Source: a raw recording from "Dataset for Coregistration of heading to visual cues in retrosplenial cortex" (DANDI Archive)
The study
The authors image calcium activity in retrosplenial cortex of awake, head-fixed mice inside an air-floated circular chamber with visual cues on its wall. A motor turns the chamber and the mouse walks with the floor, so its heading relative to the cues changes while its head stays still. The collection was made to study how this region relates the sense of heading to visual landmarks; other recordings vary lighting, cues or the imaged cells and axons.

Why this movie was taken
It is one recording of many, from a session with identical cues on opposite walls; it was not chosen for what it shows. Male mouse SKKS088 expresses GCaMP6s (brighter when a neuron fires) in excitatory neurons (Slc17a7-Cre); cell bodies and neuropil are imaged. One two-photon fluorescence panel, 1.82 µm per pixel, about 690 µm across. The clip is an excerpt: 180 frames, 0 to 53.7 s, each averaging 3 raw frames (about 0.3 s), binned 2x2 and lightly smoothed, with fixed contrast and no motion or bleaching correction. Chamber still 0.0–3.8 s, then turning at about 20 degrees/s to the end; back at the starting heading (about -155 degrees) at 22.3 and 40.6 s. Whether the lights were on is not recorded. The picture may be rotated or mirrored.

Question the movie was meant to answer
Does the activity of individual neurons vary with chamber movement or with heading relative to the two identical cues, and if so, how?

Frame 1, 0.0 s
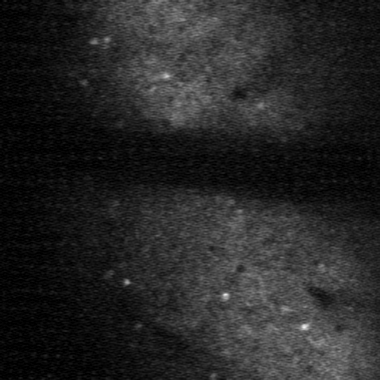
Excitatory neurons of the retrosplenial cortex fill this field, their cell bodies embedded in neuropil, the mesh of dendrites and axons that gives the diffuse glow. Because GCaMP6s brightens as calcium enters during spiking and fades over roughly a second or more, each cell reports a smoothed, delayed version of its firing. The broad dark band dividing the tissue is probably the midline with its overlying venous sinus, which would put the two hemispheres on either side. Smaller dark gaps are probably blood vessels, which lack the indicator and block light.

In other work, retrosplenial neurons combine head-direction, self-motion and visual signals, and some fire at particular headings. Rotation past two identical cues asks whether a cell responds once per turn, following true heading, or twice, about 180 degrees apart, following the repeated view. A cell driven by movement itself should instead change when turning starts.

The chamber is now still, at about -155 degrees. Only a handful of compact, soma-sized spots stand out from the neuropil, including two bright ones in the close-up, while most neurons are indistinguishable from it. That fits sparse activity, but one frame cannot separate a firing cell from one with high resting fluorescence.

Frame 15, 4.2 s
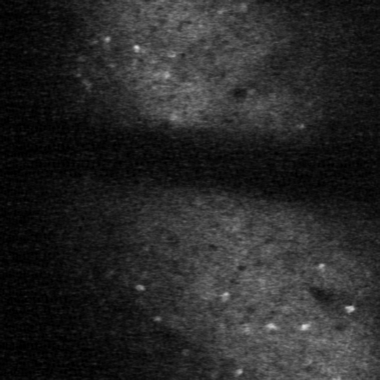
Individual neurons are switching in and out of activity while the chamber is still, so neither turning nor a changing view is needed to drive them. One cell that was bright at the start fades within about 1.5 s and partly recovers by 3.6 s. Another peaks near 2 s and then dims, so both signals include spiking, not just high resting fluorescence. Other cells join at different times: one beside the latter by 0.6 s, and one above the large dark gap by 2.7 s. The surrounding neuropil stays nearly constant, which argues against a shared brightness change. The drive could be internal state, small movements or the held heading; these cannot be separated here.

Turning began at 3.8 s, and two cells, one beside the large gap and one across the midline, are newly bright at 4.2 s. GCaMP6s rises fast enough for a movement response, but heading has shifted only about 8 degrees, and similar onsets occurred at rest, so chance timing remains plausible.

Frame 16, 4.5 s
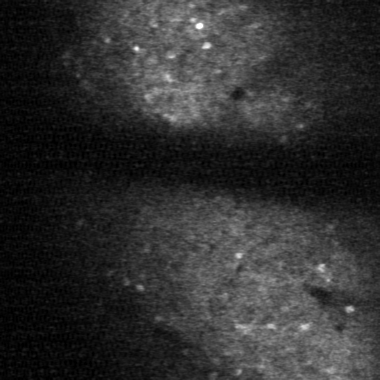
Retrosplenial activity surges in both hemispheres about 0.7 s after turning begins. The neuropil glow, which varied by only a few per cent at rest, rises by about a quarter within 0.3 s on both sides of the midline. Because this glow sums calcium in many dendrites and axons, it probably reports shared input at movement onset. In other work, turning-speed signals here rely mainly on vestibular input, with vision adding to them (PMC8823706). This mouse's head stays still, so walking, visual motion or arousal are likelier drives.

Several cells appear with the surge, including a very bright one with two neighbours in the upper hemisphere and one near a small vessel across the midline. Another lower-hemisphere cell loses about half its contrast.

The imaging plane has probably shifted slightly too, since fine texture changes and the small vessel profile above the midline becomes rounder and sharper. Some onsets may therefore be cells coming into focus. Heading has changed only about 10 degrees, so none shows heading tuning yet. Cells that return at the same heading will be more convincing.

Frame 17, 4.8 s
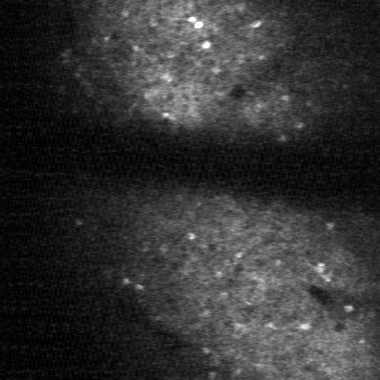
The shared surge keeps growing about 1 s into turning, with the neuropil now roughly 40% brighter than at rest in both hemispheres and heading only about 16 degrees from the start. The very bright upper-hemisphere neuron holds its signal while its two neighbours brighten further. A population response to movement onset explains the trio and the diffuse rise together, since out-of-focus drift alone would not be expected to lift the glow so evenly on both sides.

Tissue movement is probably still mixed in. Several cells appear at once, while another upper-hemisphere cell loses about two fifths of its contrast within 0.3 s. Small soma-sized dark spots emerge in the neuropil, probably nuclei or unlabelled cell bodies, and a thin process, perhaps a dendrite, now shows beside the pair above the large gap. One newly visible lower-hemisphere cell has a C-shaped outline, as expected when the indicator is kept out of the nucleus. These onsets follow movement in time, but one start cannot separate walking, visual motion, arousal and focus, and none yet shows heading tuning.

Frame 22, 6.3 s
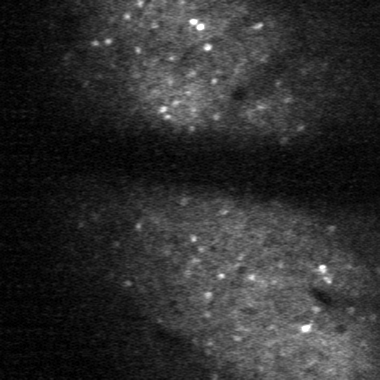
The shared surge begins to ease while neurons rise and fall on their own schedules, as heading moves from about 16 to 45 degrees past the start. The neuropil peaks near 5.1 s and is still about 20 to 30% above rest at 6.3 s. At the midline edge of the upper hemisphere, a cell beside an already bright one emerges at 5.4 s, climbs to about 6.0 s and then eases slightly. The lower-hemisphere cell that was brightest at rest strengthens again by 5.7 s and stays bright, while the one beside the large gap fades over roughly a second, as GCaMP6s would after spiking slows. Such different timing needs cell-specific firing on top of the shared rise.

The upper trio has stayed bright since 4.5 s, as heading changes by some 35 degrees. This could reflect the movement response, broad heading tuning or better focus.

Depth drift has not ended. A diagonal dark band, probably a vessel, becomes clearer beside the round one, and several cells appear together at 6.3 s. Those latest onsets are therefore the least trustworthy, and no heading has yet repeated.

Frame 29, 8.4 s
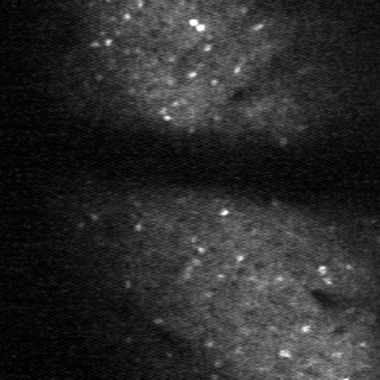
Different neurons take over as heading moves from about 45 to 90 degrees past the start, a turnover that could reflect heading tuning, though this is still the first pass. In the lower hemisphere, the central cell beside the small vessel, which first appeared at 4.5 s and had dimmed, brightens again from 6.9 s, peaks near 7.5 s and wanes. The brightest cell there at 6.3 s fades by 8.4 s, a pace consistent with calcium clearing after firing slows. A cell near the midline flickers, then is strong from 7.8 s, when another appears deeper in that hemisphere and persists.

In the upper hemisphere, one cell switches on by 6.6 s and another builds up by 7.8 s. The close pair in the trio stays bright while their third neighbour dims by 8.4 s, so the trio no longer behaves as a unit. A shared movement signal explains that less well than separate inputs.

The neuropil surge has faded to about 15% above rest. The tissue also moves sideways by about 5 µm between 7.8 and 8.4 s and the vessel profiles blur, so motion may contribute to the late dimming.

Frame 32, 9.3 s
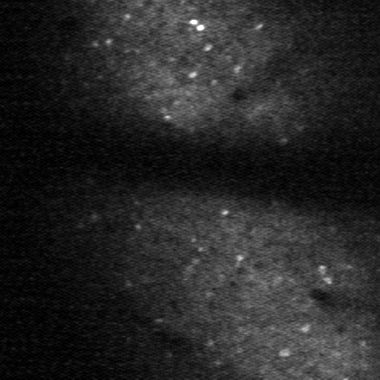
The population surge that followed the start of turning has ended, although the chamber still turns at the same speed. As heading moves from about 90 to 105 degrees past the start, the neuropil falls from about 15% above rest to its resting level in both hemispheres, and many neurons dim with it. The shared response was therefore transient, lasting about 5 s, as expected for arousal or movement onset followed by adaptation rather than steady drive by rotation.

The strong lower-hemisphere cell near the midline and the persistent one deeper in that hemisphere both dim steadily over 0.9 s, slowly enough for calcium clearing. A cell farther from the bright centre of that hemisphere nearly sinks into the neuropil, and the bright cell at the upper hemisphere's midline edge weakens too. The round vessel darkens and sharpens again by 9.3 s, so a depth shift may add to this.

The loss is uneven. The close upper pair stays very bright, though display saturation could hide a modest decline, and the central lower-hemisphere cell holds its signal. Above the large gap, one cell dims while its partner largely holds. Those differences favour cell-specific activity beneath the shared change.

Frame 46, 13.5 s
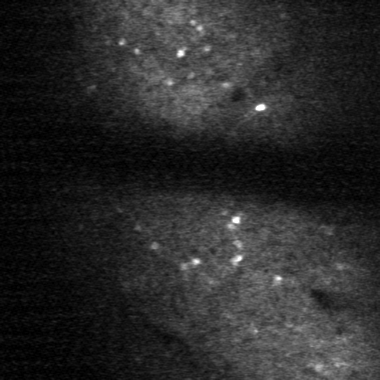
The active population has largely turned over as heading moves from about 105 to 187 degrees past the start. In the upper hemisphere, a neuron near the round vessel appears by 9.9 s, dips at 10.8 s, then stays very bright from 11.1 s. A thin process, probably a dendrite, is visible beside it by 13.5 s. Another upper neuron, closer to the early pair, switches on at 13.2 s and is strong at 13.5 s. Across the midline, the earlier bright cell sinks away while its neighbours build up over 2 to 3 s, one becoming strong at 13.5 s. The central cell, active on and off since 4.5 s, surges again by 11.4 s, and an adjacent cell joins it later.

The close upper pair, bright since 4.5 s, fades from about 12 s although turning continues, one member by half and the other by a third. Constant drive from movement explains that poorly; broad heading tuning, adaptation or residual depth drift could.

The identical-cue view began repeating near 13.1 s, so whether the pair re-brightens over the next seconds will test for a twice-per-turn response.

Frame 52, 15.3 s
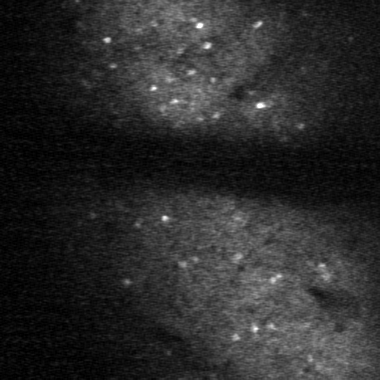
Active neurons turn over again as heading moves from about 187 to 224 degrees past the start, but the tissue also jumps by about 4 µm at 13.8 s. In the lower hemisphere, the strong midline cell dims by 14.1 s and nearly merges with the neuropil by 15.3 s, while the central cell fades more gradually. Deeper there, one cell flickers before brightening at 15.3 s, and a separate cell switches on at 15.0 s. In the upper hemisphere, the neuron that came on at 13.2 s wanes, and several others emerge from 14.7 s.

The staggering suggests cell-specific firing, but the late cluster of onsets coincides with a blurred round vessel, a clearer diagonal band beside it and loss of the dendrite. A changed imaging plane therefore probably contributes.

The neuron beside the vessel remains bright. Of the close upper pair, one member climbs back to full brightness by about 15 s while the other stays dim. Its return during the repeated view is what a twice-per-turn cell would do, but it follows the tissue jump, and its partner's silence shows that the two neurons have different inputs.

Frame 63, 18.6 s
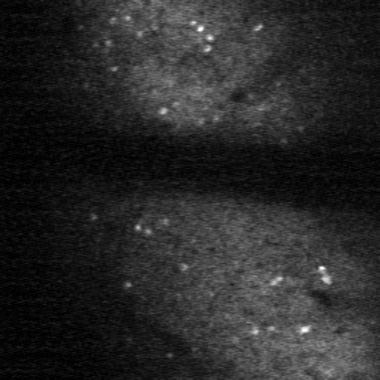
Several lower-hemisphere neurons fire in overlapping sequence as heading moves from about 225 to 290 degrees past the start. Two adjacent cells in the middle of that hemisphere are bright by 15.9 s, one of them for the second time since 13.5 s, and fade after 17.4 s. One cell beside the large gap surges by 16.5 s, while its neighbour, about 20 µm away, follows by 17.4 s. Deeper, another emerges from 16.5 s and is still bright at 18.6 s. These rises and slower decays fit calcium entry and clearing, and the staggering argues against one shared depth shift.

In the upper hemisphere, the neuron beside the round vessel fades gradually into the neuropil, ending a bright period spanning roughly 90 degrees of turning. Broad heading tuning could explain that, but so could gradual loss of focus, because the fade follows the tissue jump at 13.8 s. A return near 20.6 s would suggest twice-per-turn tuning; a return only near 30 s would suggest once.

The whole tissue shifts sideways by about 5 µm by 18.6 s, so the final widespread dimming may partly reflect brain motion.

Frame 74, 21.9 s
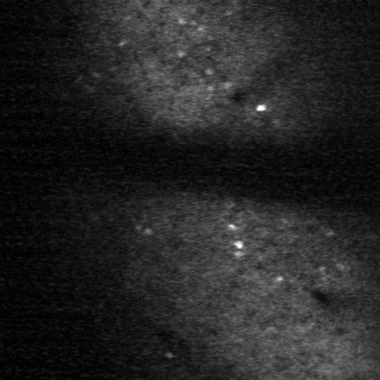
A group of neurons on both sides of the midline returns together, and the tissue returns with them. The neuron beside the round vessel, inactive at 18.6 s, is bright by 19.8 s and very bright from 20.4 s, about 180 degrees after its earlier bout. Across the midline, two neighbouring neurons emerge at 19.8 s and are strong by 20.4 s, while a third touching one of them builds until 21.3 s.

Twice-per-turn tuning predicts such a return, but so does the imaging plane. The background texture again resembles that of 10 to 13 s, when the vessel-side neuron was bright and the same two lower neurons were building up. All were lost after the tissue jumped at 13.8 s. The brightest lower neuron now is not the central cell that surged at 11.4 s: it lies about 25 µm closer to the midline, and that earlier cell stays dark. The half-turn spacing therefore cannot be credited to heading.

Meanwhile, the pair above the large gap and the bright deep cell fade over 1 to 2 s, as calcium clearing would allow. Several faint upper cells sharpen together at 21.3 s, then dim, which also fits depth motion.

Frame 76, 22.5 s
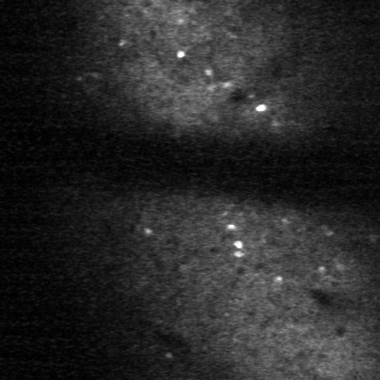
One upper-hemisphere neuron roughly doubles in brightness at 22.5 s, just as the heading completes its first full turn. It had already climbed to a moderate level between 20.4 and 21.3 s, so this is a second step rather than a first onset. A thin process, perhaps a dendrite, also becomes faintly visible beside it. The same place was bright at 13.2 to 14.4 s, near 190 degrees, so its two strong bouts lie about half a turn apart, as twice-per-turn tuning predicts. The very bright upper cell of 4.5 s lay about 60 µm away and is a different neuron, so this is not a return at the starting heading.

The neuron beside the round vessel stays very bright, as do two strong cells across the midline, while the one touching the lower of them holds or gains slightly. This fits continued spiking in an unchanged imaging plane.

Small dark spots sharpen in the lower hemisphere and neuropil texture changes, so a slight depth shift may add to some increases. The upper step far exceeds its neighbours' changes, which favours firing.

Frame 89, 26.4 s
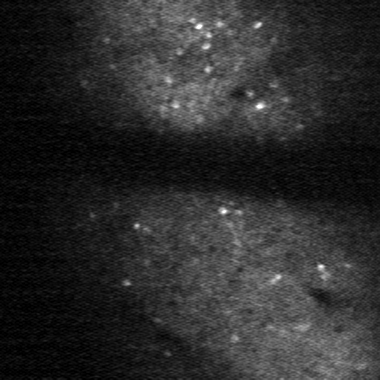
The active population turns over again as heading moves from the starting direction to about 80 degrees past it on the second turn, and a tissue jump of about 4 µm at 25.5 s accounts for much of the change. In the lower hemisphere, one of the three central cells dims by 23.1 s while the two beside it hold, so its fade looks cell-specific. All three have nearly vanished by 25.8 s, just after the jump, and many upper cells then emerge together as fine neuropil texture changes. These losses and onsets are weak evidence about firing.

The upper neuron that stepped up at 22.5 s stays very bright until 25.2 s, then fades over about 1 s. Its bout covers only about 55 degrees, and the decline is slow enough for calcium clearing, although it too coincides with the jump. With the bout near 13.5 s it remains a half-turn candidate.

The neuron beside the round vessel remains bright, though smaller by 25.8 s. It was not bright at these headings on the first turn, which argues against tuning to them, unless it was then out of focus.

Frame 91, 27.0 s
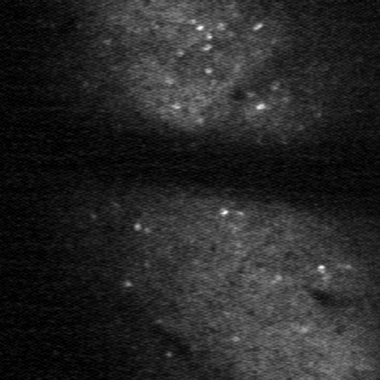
Most active neurons keep their signal as heading moves from about 80 to 92 degrees past the start on the second turn, so many of the cells that emerged late in the last interval have now stayed visible for several frames. The clearest loss is an elongated cell, or touching pair, in the middle of the lower hemisphere, which fades steadily over 0.6 s. Calcium clearing after spiking slows could contribute. The round vessel changes shape, however, a faint dendrite-like streak below the bright midline cell fades, and the tissue shifts by about 2 µm, so defocus probably contributes too. The small cell touching the round vessel also weakens, while the bright neuron beyond it holds.

In the lower hemisphere, the bright midline cell and the brighter of the two above the large gap persist. The midline cell lies within about a micrometre of the one that was strongest near this heading on the first turn, around 8 to 9 s, so it is probably the same neuron. This hints at heading-related activity, but two passes with moving tissue cannot establish it.

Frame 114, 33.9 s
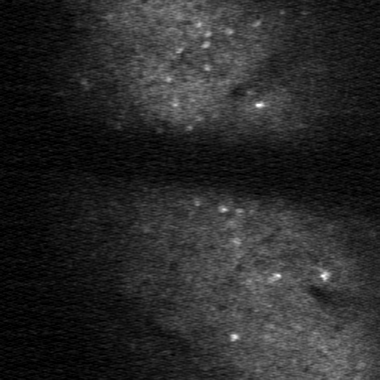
The strong central neuron of the lower hemisphere comes back as heading moves from about 94 to 230 degrees past the start, but so do its neighbours. It recovers at 28.2 s, stays bright until 32.4 s and is weak by 33.9 s, about 120 to 200 degrees. Its previous bright spell ended only about 2 s before the recovery, when the tissue jumped at 25.5 s, so the gap probably reflects focus. The cell bright at 11.4 s was another neuron about 25 µm away, still dark, so half-turn tuning is not supported here. The neuron beside the round vessel stays visible throughout.

The upper neuron bright at 13.5 and 22.5 s has a moderate bout at 31.8 to 33.0 s, again half a turn later. That spacing is suggestive, though the bout is half as bright.

By 33.9 s, a mid-hemisphere cell, one above the large gap and a deeper one are bright together. Each lines up with a cell that was bright near this heading at 15.9 to 17.4 s, the better sign of once-per-turn firing. The tissue has again shifted about 3 µm, so focus may contribute.

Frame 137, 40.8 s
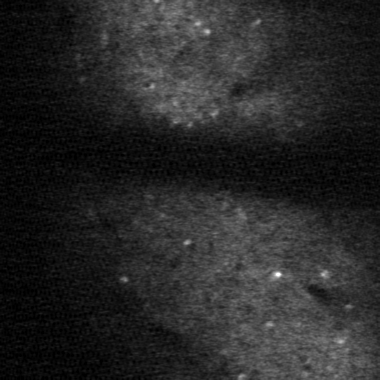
Lower-hemisphere neurons repeat part of their earlier sequence as heading moves from about 230 degrees past the start to a second full turn. The mid-hemisphere pair becomes very bright by 35.1 s and fades from 37.2 s, and the cell above the large gap fires with it. All three occupy the same places as the cells that fired at these headings one turn earlier. This fits once-per-turn heading tuning, but one member of the pair and the cell above the gap brighten again together at 39.6 s, so heading alone is not enough. The tissue is also back in a state resembling that of 15 to 18 s, which would help the same cells reappear.

The neuron beside the round vessel fades by 36.3 s, and the central group is lost over the same few seconds, as texture changes and the tissue moves by several micrometres. Their shared loss points to focus. The absence of a vessel-side return near 38.4 s is therefore no test of twice-per-turn tuning.

Elsewhere, one lower cell flares by 37.2 s and decays over about 2 s. At 40.8 s no upper neuron repeats the 22.5 s step, though defocus could hide one.

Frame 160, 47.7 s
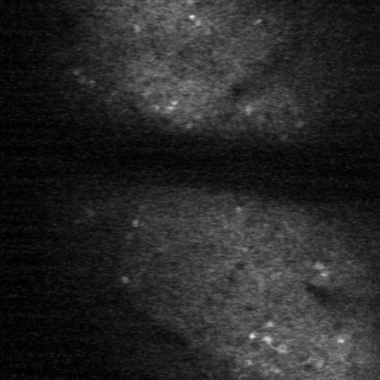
Lower-hemisphere neurons fire in a staggered succession as heading moves from about 4 to 140 degrees past the start on the third turn. One mid-hemisphere cell is bright at first, its touching partner strengthens by 43.2 s, and both nearly vanish by 46.5 s. The partner's firing near 50 to 80 degrees falls well outside the 230 to 290 degrees at which it fired on both earlier turns, which weakens strict heading tuning. Deeper there, one cell flares at 43.2 s and fades, another peaks near 45.3 s, and a third, about 30 µm from the first, rises to a peak near 47.4 s. In the upper hemisphere, activity passes from one member of the early close pair to the other around 46 s. Such local hand-offs fit cell-specific input better than one shared tissue shift.

A cell at the lower hemisphere's midline edge emerges at 45.3 s and peaks near 46.5 s. It lies about 27 µm from the midline cell that was bright near 90 degrees on both earlier turns. That earlier cell is silent now, so its heading response has not repeated, unless it is out of focus.

No strong central neuron is evident by 47.7 s, but the tissue state differs from the one in which it was seen.

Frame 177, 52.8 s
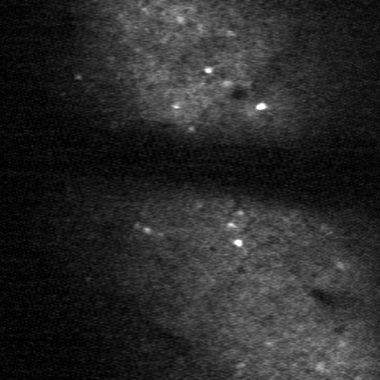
Neurons continue to hand activity on as heading moves from about 140 to 245 degrees past the start on the third turn. At the lateral end of the lower hemisphere's bright tissue, one cell surges by 48.6 s and wanes after 50.4 s, while its neighbour, about 20 µm away, appears at 50.4 s and outlasts it. Their opposite changes at one site argue for separate spiking rather than drift. The loss of the deep cluster and several upper cells together by 48.6 s is less specific and probably includes defocus.

From 51.6 s the neuron beside the round vessel becomes very bright, followed by another upper cell and the central lower group. Each lies where it did at 20 to 33 s. They have been absent together since about 36 s and return just after the tissue jumps at 51.0 s and its texture again resembles that earlier period. Recovery of the imaging plane probably explains their joint return better than heading does, although some of the brightness must still come from firing. These cells therefore neither support nor exclude a response repeated at each cue.

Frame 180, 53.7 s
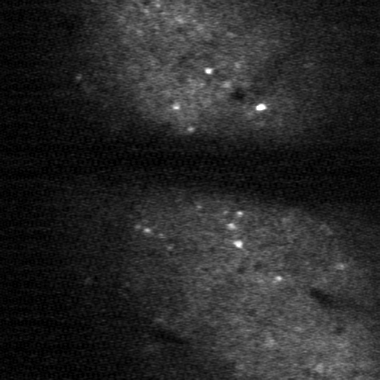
A mid-hemisphere neuron in the lower hemisphere switches on as heading moves from about 245 to 263 degrees past the start on the third turn. Absent at 52.8 s, it emerges by 53.1 s, is clear by 53.4 s and holds, as calcium entry during a burst of spikes would produce. By position it is the member of the mid-hemisphere pair that fired over a wide range of headings before. Its touching partner, and the cell above the large gap, were already strong by about 250 degrees on both earlier turns but stay dark. Their once-per-turn pattern has not repeated so far, though the imaging plane differs from the one in which they fired.

The central group and the bright neuron near the round vessel stay active, while the central cell closest to the midline brightens by 53.1 s. A vessel-like dark band at the lower hemisphere's far edge sharpens by 53.7 s, so a slight depth shift may contribute.

Steady turning coincides with different cells rising and falling, which argues against constant drive by movement. Neither once-per-turn nor half-turn tuning is established.

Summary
Excitatory retrosplenial neurons fire in separate bouts, each a quick GCaMP6s rise and a slower fade as calcium enters and is cleared. Before turning (0–3.8 s), a few cells already switched on and off. About 0.7 s after turning began, the neuropil of both hemispheres brightened together, peaking some 45% above rest near 5.1 s, and many cells appeared. This shared surge returned to resting level by 9.3 s although turning continued. Texture and vessel shapes also changed, so a depth shift accompanied it.

After that the active group kept changing, but the tissue moved between recurring states, with jumps of 3–5 µm at 8.4, 13.8, 18.6 and 25.5 s and smaller shifts near 34 and 51 s. The neuron beside the round vessel and a central lower-hemisphere group were visible mainly at 10–14, 20–33 and after 51.6 s, when the background looked alike. A mid-hemisphere pair and a cell above the large gap fired at 16–18 and 34–37 s. Individual firing therefore rides on shared tissue motion.

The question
The movie answers partly. Activity changes when the chamber starts to turn: a transient population rise, not a sustained one. There is only one start, so walking, visual motion, arousal and focus cannot be separated. Constant movement drive explains the later activity poorly, since cells start and stop at steady speed.

Heading tuning is unproven. The best once-per-turn candidates, one cell of the mid-hemisphere pair and the cell above the large gap, fired near 230–290 degrees past the start on the first two turns. Both also fired elsewhere (39.6, 43–44 s), and neither had returned by 53.7 s, when the tissue state differed. The best half-turn candidate is an upper neuron with bouts near 13.5, 22.5 and, weakly, 32 s, but none near 41 or 50 s. The vessel-side and central repeats follow the imaging plane, and the central cells at 11.4 and 20.4 s are different neurons. Across the 60 brightest cells, activity on turns one and two is barely correlated (mean 0.07).

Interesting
1. The population surge at turn onset lasts only about 5 s. A brief arousal or movement-onset signal may reset or prime the heading network before cell-specific input takes over. Confidence that it includes real activity is fairly high, because the glow rises in both hemispheres; its cause is open. Repeated starts in light and dark, with pupil and gait tracking and passive rotation of the wall alone, would separate the drives.

2. Neighbouring neurons often have different timing: at the lateral lower site (48.6–50.4 s), and in the touching mid-hemisphere pair, where one fires without the other at 39.6 and 53.4 s. Such close cells share most tissue motion, so this is the firmest sign of cell-specific input. I am fairly sure the timing differs, but not why. Paired recording or single-cell photostimulation would test for separate inputs or mutual inhibition.

3. The brain seems to move between recurring positions, perhaps with posture or gait: background texture at 10–13, 21–25, 28–33 and after 51 s is alike, and differs from that at 5–8, 15–18 and 36–48 s. Confidence is fairly high that motion recurs, moderate that it is in depth. Such movement could imitate heading tuning. Matching frames to a z-stack with an activity-independent second label would test it, as z-motion correction has done elsewhere (PMC7318612).

